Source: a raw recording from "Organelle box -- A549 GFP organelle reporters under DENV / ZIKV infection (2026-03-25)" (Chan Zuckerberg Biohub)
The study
Live human lung adenocarcinoma A549 cells, each well carrying one GFP-tagged organelle marker (NPM1, H2BC21, ACTB, SLC3A2 or G3BP1), were imaged in 3D every 6 h on a spinning-disk confocal, in two uninfected wells, one dengue-infected and one Zika-infected well per marker. The collection allows organelle reporters and cell form to be compared between conditions.

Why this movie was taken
It is one of 9 fields of the dengue well (C5) with GFP-G3BP1, a marker for stress granules; nobody chose it for what it shows. Left: GFP, the archive's maximum projection, which may not span the whole cell depth (gamma 0.7, fixed contrast, brightest parts can saturate). Right: label-free phase reconstructed from brightfield, one plane. Four frames, at 0, 6, 12 and 18 h after the first; filming began a few hours after virus was added, dose not given. 0.353 µm per pixel as stated. No channel reports which cells are infected. Cells can move, divide or detach unseen between frames; bleaching, drift and focus are uncorrected. Fields of one well may overlap and are not independent replicates.

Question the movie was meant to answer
Does the distribution or brightness of GFP-G3BP1, or the number and form of the cells, change over 18 h in a dengue-exposed well, and in which cells?

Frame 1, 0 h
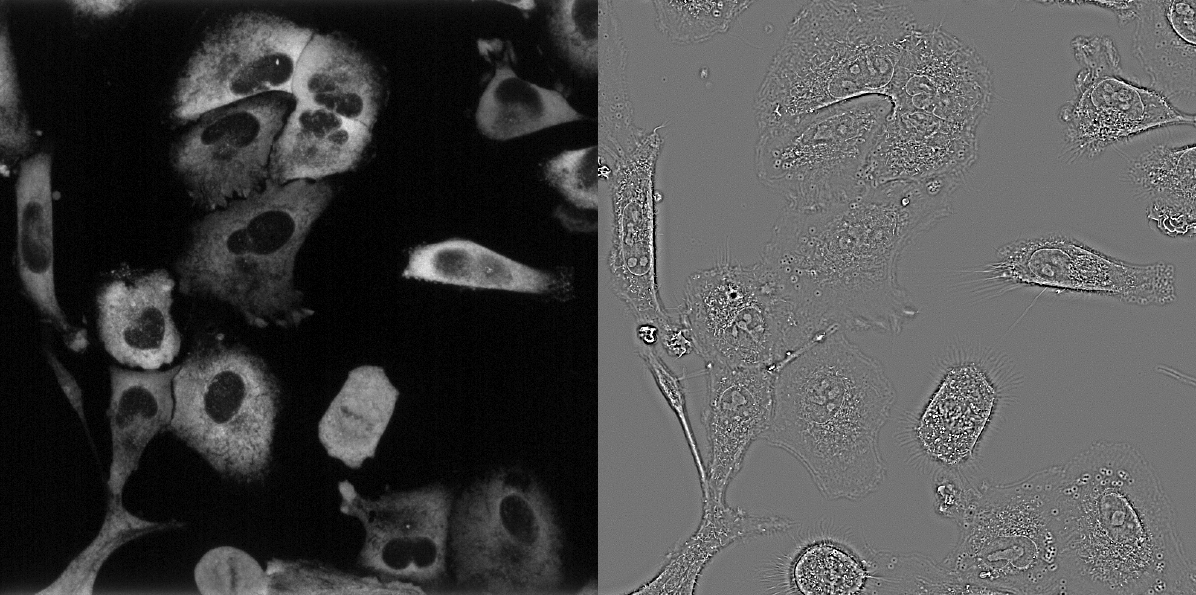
A549 cells spread on the substrate, crawl and divide, and each carries GFP-tagged G3BP1, an RNA-binding protein that normally circulates through the cytoplasm. In other work, when stress kinases (PKR among them, which senses double-stranded RNA) stall translation, released mRNAs crosslink G3BP1 into stress granules within tens of minutes. Dengue replicates on remodelled ER membranes and often blunts this response; its non-coding RNA can bind G3BP1. The movie therefore tests whether the protein condenses, redistributes or changes in amount, although granules could form and dissolve between 6 h samples.

Now the protein is in its dispersed state: GFP-G3BP1 fills the cytoplasm and is largely excluded from nuclei, with no field-wide granules. Isolated bright specks, as in the elongated cell and a cell below it, are too few to call a stress response. Neighbours differ severalfold in signal, probably from uneven reporter expression and cell thickness, so brightness cannot identify infection. Several cells have lobed or multiple nuclei, plausibly an A549 trait. Two cells appear to be in mitosis: their nuclear exclusion is lost, G3BP1 fills the cell around a faint dark bar, probably aligned chromosomes, and retraction fibres anchor the shrunken body. At least part of the population is thus still cycling hours after virus addition.

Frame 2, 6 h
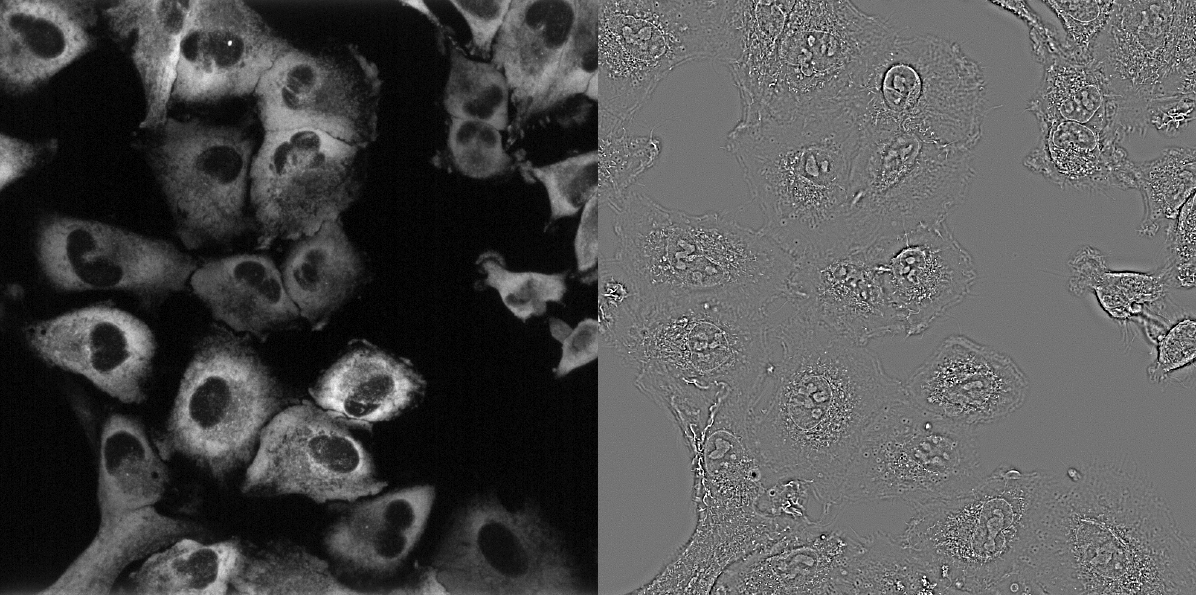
The population is dividing: the two mitotic cells have left mitosis, and G3BP1 is again shut out of nuclei throughout the field. Where the central metaphase cell stood, two spread cells now lie side by side, probably its daughters, although the brighter could be the elongated cell, which has left its former place. Two other pairs look newly divided. Near the upper edge, two compact cells of matching GFP level sit pressed together close to where a single, similarly bright cell was. Near the elongated cell's old place, two small cells are joined by a thin strand, perhaps its daughters; 6 h steps cannot settle either case. No cell is clearly in mitosis now. About 30 cells occupy the field against 22 before, through division and probably also migration, so early virus exposure has not visibly stopped growth or motility.

The stress response still shows no sign of being switched on: GFP-G3BP1 remains dispersed, with only isolated specks. In several cells it is densest around the nucleus, with small dark gaps that are probably organelles excluding cytosolic protein. The gaps could include ER altered by dengue, but similar mottling was already present at 0 h. This fits uninfected cells, early infection or a suppressed response equally well.

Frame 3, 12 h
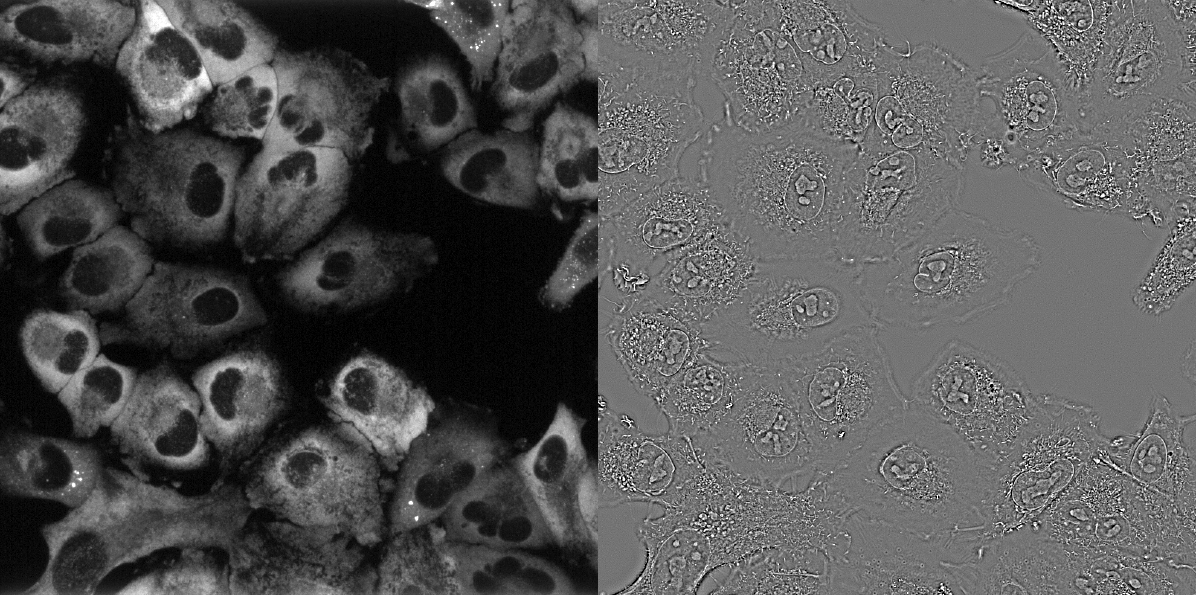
GFP-G3BP1 has begun to gather into foci in a minority of cells, the first multi-cell change in its distribution. The narrow cell at the edge of the gap holds many small puncta. A cell with a bilobed nucleus below the gap carries two bright foci a little over a micrometre across plus fainter specks, and two more cells, at the top and lower left, have similar spots. The bilobed cell is probably the one that was almost smooth at 6 h, so its foci would be new.

The larger foci are probably stress granules, meaning translation has stalled there. The small puncta could instead be the G3BP1 bodies that form when double-stranded RNA activates RNase L, known from A549 cells (PMC7008361). Uninfected fields at the same hour show only isolated specks, while two other fields of this dengue well also contain punctate cells, so handling stress or reporter aggregation alone is unlikely. Cell-to-cell differences would fit viral RNA reaching a sensing threshold asynchronously, but infection is not marked. Much G3BP1 remains dispersed even in these cells.

Most neighbours stay smooth and well spread, and cells now fill more of the field, so there is no general collapse. The bilobed cell is dim and its brighter neighbours lack foci, so reporter abundance alone does not explain condensation.

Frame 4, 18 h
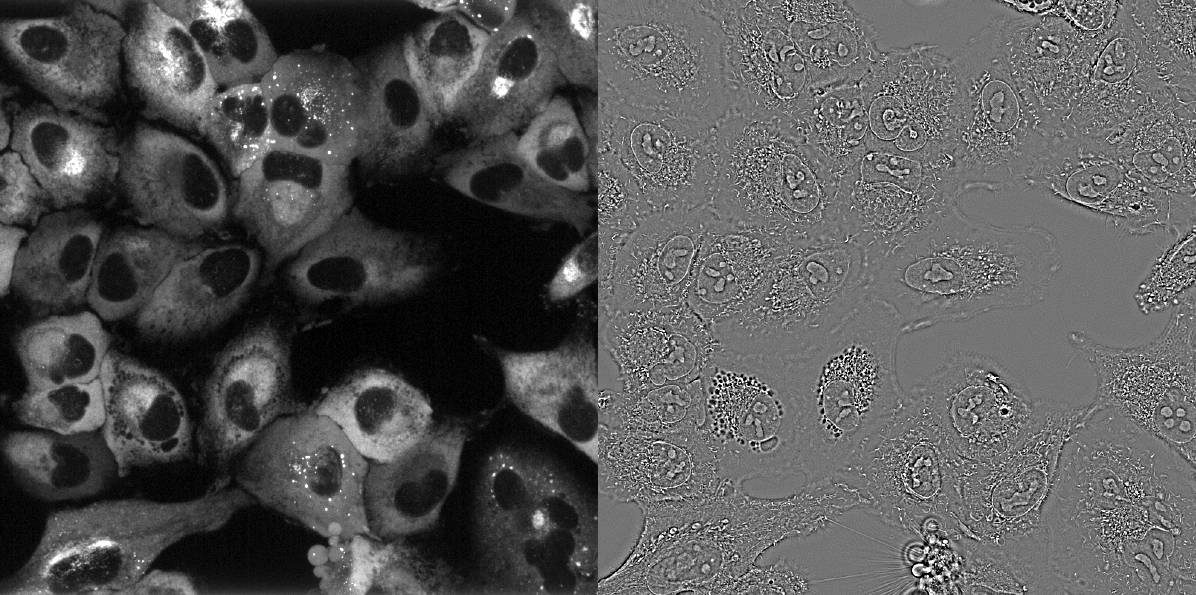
G3BP1 condensation has spread and now takes two forms. In one, many puncta scatter through the cluster of lobed-nucleus cells near the top, smooth at 12 h, surround the nucleus of a cell below the gap, and dot a large multinucleate cell. These could be stress granules or, especially the smallest, RNase L-dependent G3BP1 bodies. The earlier bilobed cell and the lower-left cell have probably both lost their bright foci, so such assemblies may dissolve.

In the other, about seven cells pack G3BP1 into a dense mass beside the nucleus, typically 5 to 10 µm across and roughly three times brighter than its surroundings, partly at saturation. The narrow cell, full of puncta at 12 h, now carries such a mass, so puncta may have merged there or been replaced. Flaviviruses gather ER into a perinuclear replication compartment (PMC10754076) that could be recruiting G3BP1; Golgi crowding or aggregation remain possible, but thickness alone is unlikely. A weaker zone presses on an indented nucleus in the flattened-nucleus cell.

Two neighbouring cells have filled with round bodies a micrometre or two across that exclude G3BP1. In phase these are darker than the cytoplasm, whereas the dense nucleoli are bright, favouring watery vacuoles over lipid droplets, although one focal plane cannot settle it. Another, at the bottom, has broken into blebs with retraction fibres, so it is probably dying. Cell number has stopped rising, though most cells remain attached, and infection is still unmarked.

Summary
GFP-G3BP1 is an RNA-binding protein that circulates through the cytoplasm and condenses with released mRNA when stress stalls translation. At 0 h it was dispersed and excluded from interphase nuclei, and two cells were probably in metaphase. By 6 h those cells had left mitosis, other pairs looked newly divided, and G3BP1 stayed dispersed. Cells in the field rose from about 22 to 36 by 12 h, through division and probably immigration, then stopped increasing.

At 12 h a minority of cells held G3BP1 foci, stress granules or RNase L-dependent bodies. By 18 h more cells were involved. Puncta scattered through the lobed-nucleus cluster near the top, smooth at 12 h, around the nucleus of a cell below the gap and in a large multinucleate cell. About seven cells packed G3BP1 into a dense mass beside the nucleus, including a narrow cell that had held puncta at 12 h. Two neighbours filled with round bodies that exclude it, and one cell blebbed, probably dying. Most cells stayed attached, and many stayed free of granules. The late, patchy onset would suit infection advancing at different rates, but that is a guess.

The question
The movie answers this partly. G3BP1 distribution does change: smooth at 0 and 6 h, foci in a few cells at 12 h, then puncta and dense juxtanuclear masses in more cells at 18 h. Foci appear in dim and moderately bright cells while brighter neighbours stay smooth, so reporter level alone does not explain them. Overall brightness shows no clear trend, and uneven expression, thickness and bleaching would confound one. Cell number rises to 12 h and is then flat, and only a few cells change form, at 18 h. Three fields from the two uninfected wells show isolated specks but no cell filled with puncta at any time, whereas two other fields of this dengue well show punctate cells by 12 h, one of them by 6 h. Condensation is thus associated with the dengue well. It remains one well, and which changed cells are infected cannot be told without an infection marker.

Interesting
1. At 18 h about seven cells pack G3BP1 against the nucleus, roughly threefold above its surroundings. Flaviviruses concentrate ER in a perinuclear replication compartment (PMC10754076), which could recruit G3BP1; Golgi crowding or aggregation could look similar, and one uninfected cell had a small patch. Confidence is moderate that the masses are real, low for their identity. Staining for dengue NS3 or double-stranded RNA, with ER and Golgi markers, would distinguish them.

2. Two neighbouring cells acquire many round, G3BP1-excluding bodies between 12 and 18 h. In phase they are darker than the cytoplasm, unlike dense nucleoli, which favours watery vacuoles, from ER or endolysosomal swelling, over lipid droplets. Another field of this well has a heavily vacuolated cell at 18 h; an uninfected cell had only a few. BODIPY, LAMP1 and an ER-lumen marker would tell.

3. The small puncta may not be classical stress granules. In A549 cells, double-stranded RNA activates RNase L and yields small G3BP1 bodies instead (PMC7008361). Poly(A)-binding protein moving into nuclei would mark RNase L, and TIA1-rich foci stress granules. Several punctate cells have lobed or multiple nuclei, but so do uninfected cells without puncta, so abnormal ploidy alone is not enough.

